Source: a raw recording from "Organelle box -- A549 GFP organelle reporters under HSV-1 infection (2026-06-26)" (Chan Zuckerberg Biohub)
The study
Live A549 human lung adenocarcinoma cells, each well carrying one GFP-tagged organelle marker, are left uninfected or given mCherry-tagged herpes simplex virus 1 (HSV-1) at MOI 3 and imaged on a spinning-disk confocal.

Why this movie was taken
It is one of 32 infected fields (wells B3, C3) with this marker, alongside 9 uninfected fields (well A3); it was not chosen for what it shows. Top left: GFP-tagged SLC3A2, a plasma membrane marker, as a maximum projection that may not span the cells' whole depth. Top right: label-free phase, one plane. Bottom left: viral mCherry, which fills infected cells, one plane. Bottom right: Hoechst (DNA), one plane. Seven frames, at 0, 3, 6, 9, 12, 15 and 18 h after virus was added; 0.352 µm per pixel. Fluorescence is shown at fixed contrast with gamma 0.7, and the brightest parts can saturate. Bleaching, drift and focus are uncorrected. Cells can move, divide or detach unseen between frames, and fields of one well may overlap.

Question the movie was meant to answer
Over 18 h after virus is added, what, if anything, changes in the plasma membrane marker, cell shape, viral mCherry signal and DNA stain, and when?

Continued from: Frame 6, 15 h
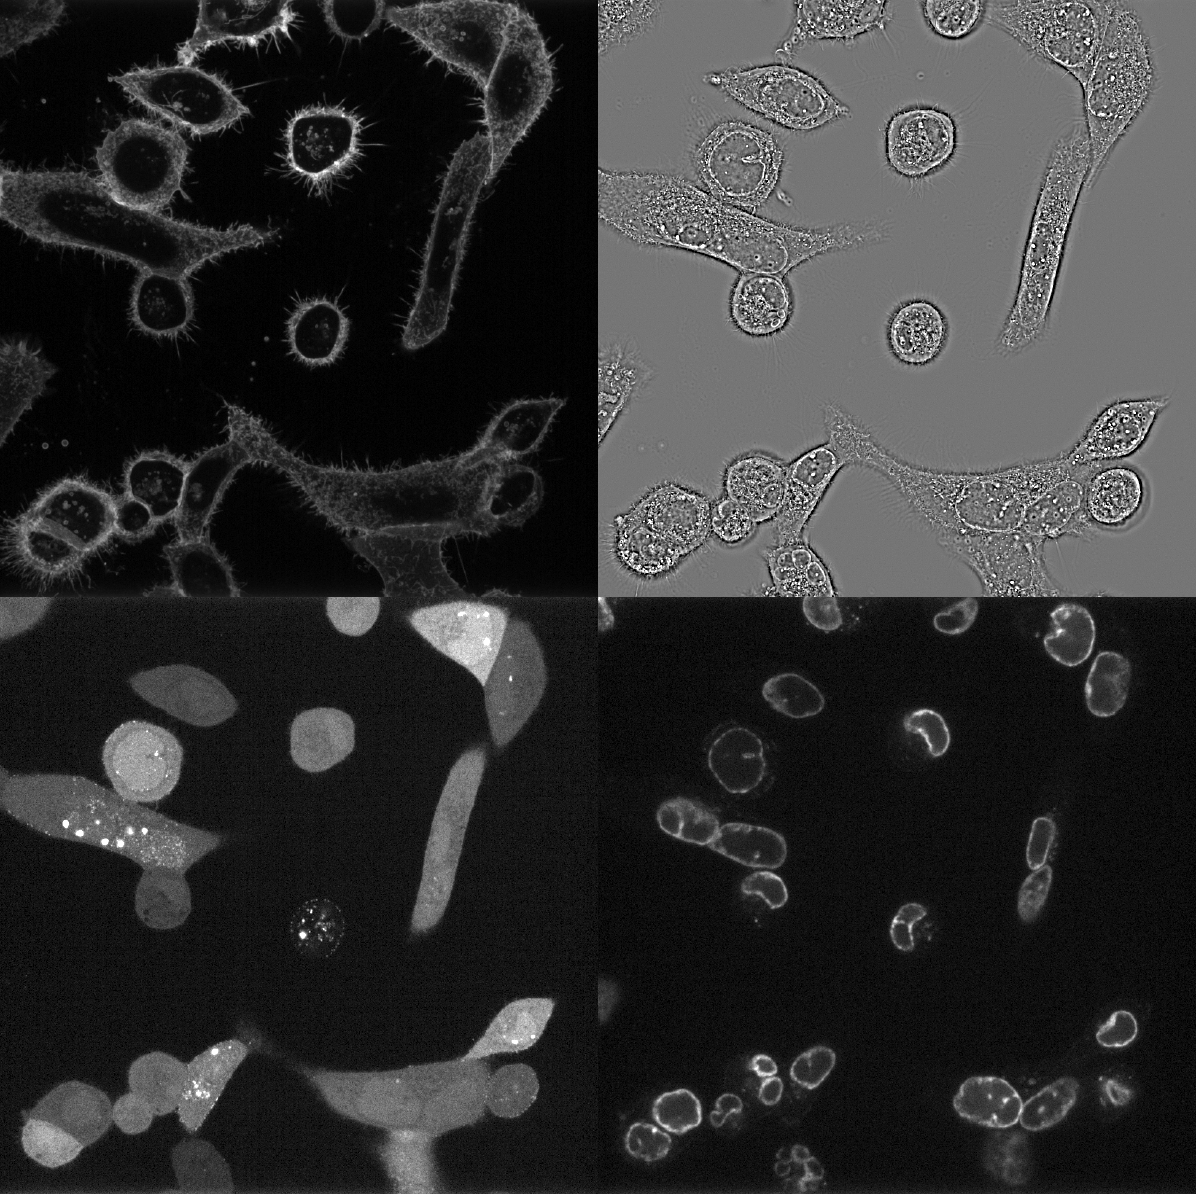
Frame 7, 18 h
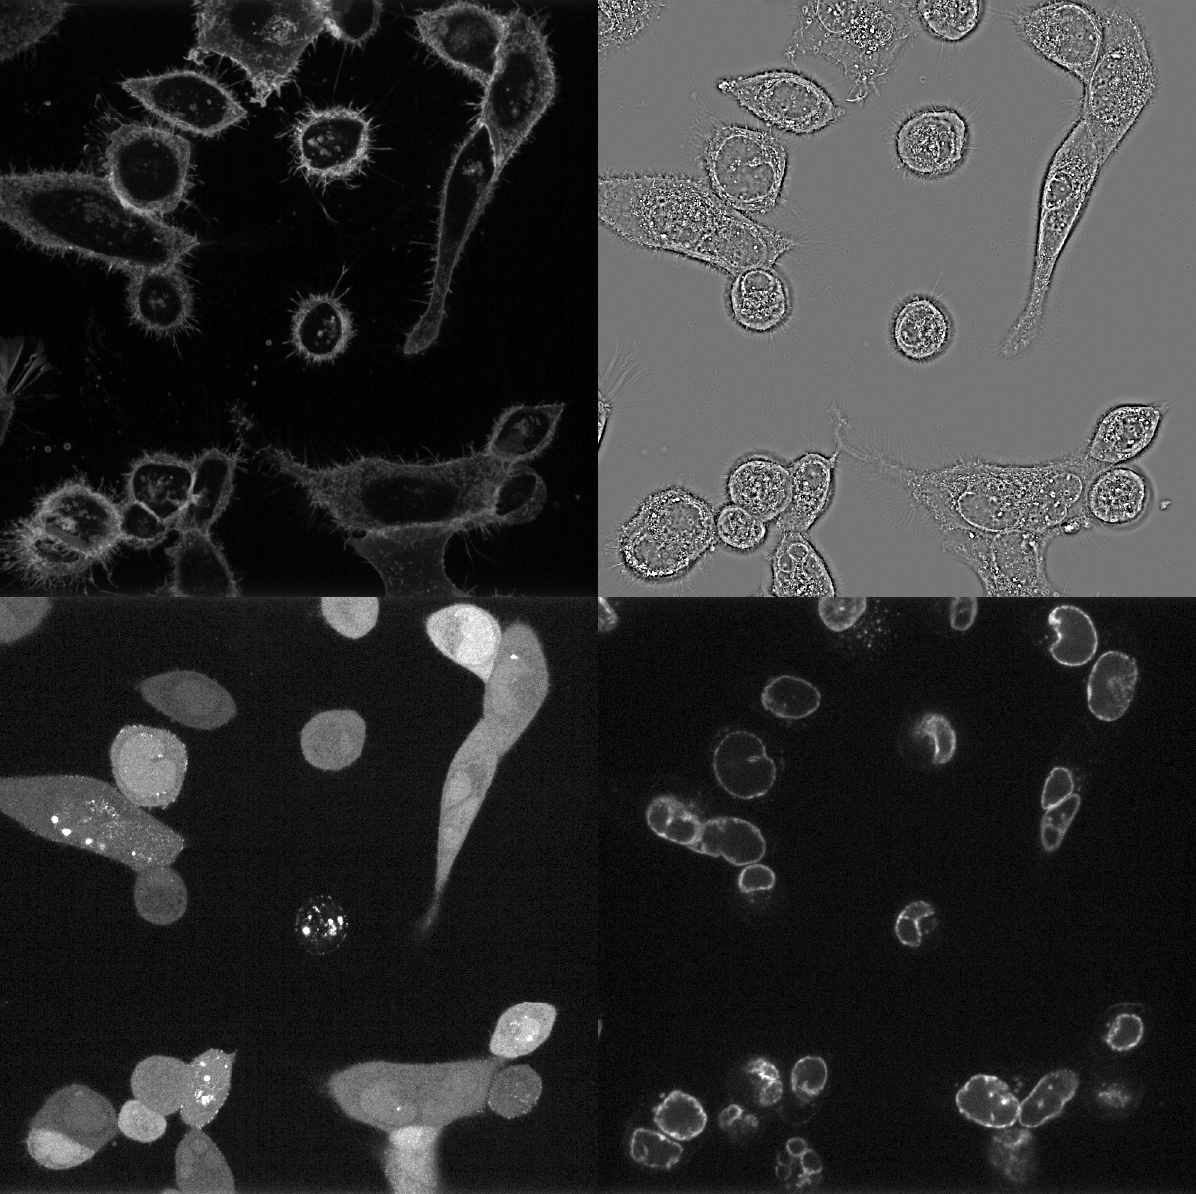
The rod and the right-hand cell of the upper-right pair are now tightly joined, and the evidence for their fusion conflicts. Their mCherry, clearly unequal at 15 h, is closely matched and runs across the junction without a step or gap. The rod's two nuclei have moved toward the junction as its tail thinned. Yet an SLC3A2 line crosses the whole neck between them. The rod has not dimmed as its partner's reporter roughly doubled, so simple dilution of the rod's contents is not evident. A small opening could equalise the reporter; overlap with coincidental gain could look the same. The brighter left-hand neighbour contracts but keeps a sharp boundary.

Elsewhere, adhesions keep yielding: the long upper-left cell has a blunt end, and the large lower cell has lost its extension toward the spindle cell, leaving SLC3A2-marked strands. Yet the top-edge cell, previously rounded and blebbing, spreads broadly without detectable mCherry or a chromatin rim, so contraction can reverse in a cell with no sign of late infection.

Reporter puncta now dot the disc-shaped polygon's margin, possibly virion-protein cargo near the surface, while the isolated central cell's puncta enlarge above only a weak diffuse haze. Chromatin rims persist. SLC3A2 still outlines every cell, with internal patches, but over an almost unchanged marked area its mean signal is now about a third below 6 h. The upper rounded cell has lost a similar share while keeping its footprint, so shape change alone does not explain the fall.

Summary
SLC3A2 marks the plasma membrane as HSV-1 infection takes hold in A549 cells. At 0 h they were mostly spread, with textured interphase nuclei and no mCherry. By 3 h some contacts had loosened; by 6 h many cells had rounded or narrowed, leaving SLC3A2-marked retraction fibres, and marked area fell from about 65% to 41% of the field. Faint mCherry appeared at 6 h, together with Hoechst-bright rims around dark nuclear interiors, consistent with replication compartments displacing host chromatin, as reported in other HSV-1 work (PMC8673650). Reporter brightened at 9 h and appeared in lagging cells by 12 h, so infection progressed asynchronously, through different entry times, differing kinetics or later spread. Two tapered cells became an evenly filled binucleate rod by 9 h, probably by fusion; its possible joining to a third cell at 18 h remains uncertain. Shape stayed dynamic: the polygon became a disc by 15 h while the upper-right pair respread. SLC3A2 outlined the cells throughout but dimmed progressively, falling by about a third between 6 and 18 h at nearly constant marked area.

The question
Largely answered for timing, less so for cause. mCherry clearly rises from undetectable at 0 and 3 h to faint at 6 h, strong in some cells at 9 h, and widespread by 12–18 h. Chromatin margination begins by 6 h, becomes common by 12 h and persists. Contacts loosen by 3 h and rounding is broad by 6 h, partly before detectable reporter and later reversible in some cells. Three uninfected fields from one well instead spread to near confluence and kept dividing, while two other infected fields contracted similarly. This links the early rounding to the infected wells, though not to viral gene expression specifically. SLC3A2 changes in arrangement: seams are lost or re-formed, fibres come and go, and internal patches become more evident late. Its visible signal also falls in all three infected fields (26–35% per marked area from 6 to 18 h) without a comparable sustained fall in the uninfected ones. Bleaching alone is therefore unlikely, but limited projection depth and focus prevent converting this into protein loss per cell.

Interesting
1. Limited syncytium formation: the rod's even reporter and missing internal seam at 9–15 h suggest glycoprotein-driven fusion, with moderate confidence. For the third cell confidence is low: reporter matches at 18 h, but an SLC3A2 line still crosses the neck. Re-merging sister cells or overlap could mimic fusion, and one uninfected field also contains a multinucleate cell. Test with two-colour cell mixing, faster z-stacks and gB- or gD-blocking antibodies.

2. Puncta with little diffuse reporter: the isolated central cell accumulates puncta through 18 h above a weak haze, despite partitioned chromatin. It may have leaked soluble mCherry, express it abnormally or have captured particles. Low confidence in any one cause. Test with a permeability dye, capsid and envelope staining, and a replication inhibitor.

3. Dimming SLC3A2 and internal patches: host shutoff could cut resupply, and other work reports loss of integrin-adhesome transcription and protein during HSV-1 infection (PMC7925104), which could also weaken adhesion. Internalisation is another route; endocytic tubules have been proposed as HSV-1 envelopment membranes (PMC7503644). CD98hc is reported recruited to the nuclear membrane during nuclear egress (PMC8146395), but no clear nuclear rim appears here. Confidence in dimming is moderate to high, in any cause low: patches also occur at 3 h and in the reporter-negative top-edge cell, and folds could contribute. Test with surface-labelled antibody uptake, lamin and endosome markers, total SLC3A2 measurement and matched full-depth z-stacks.

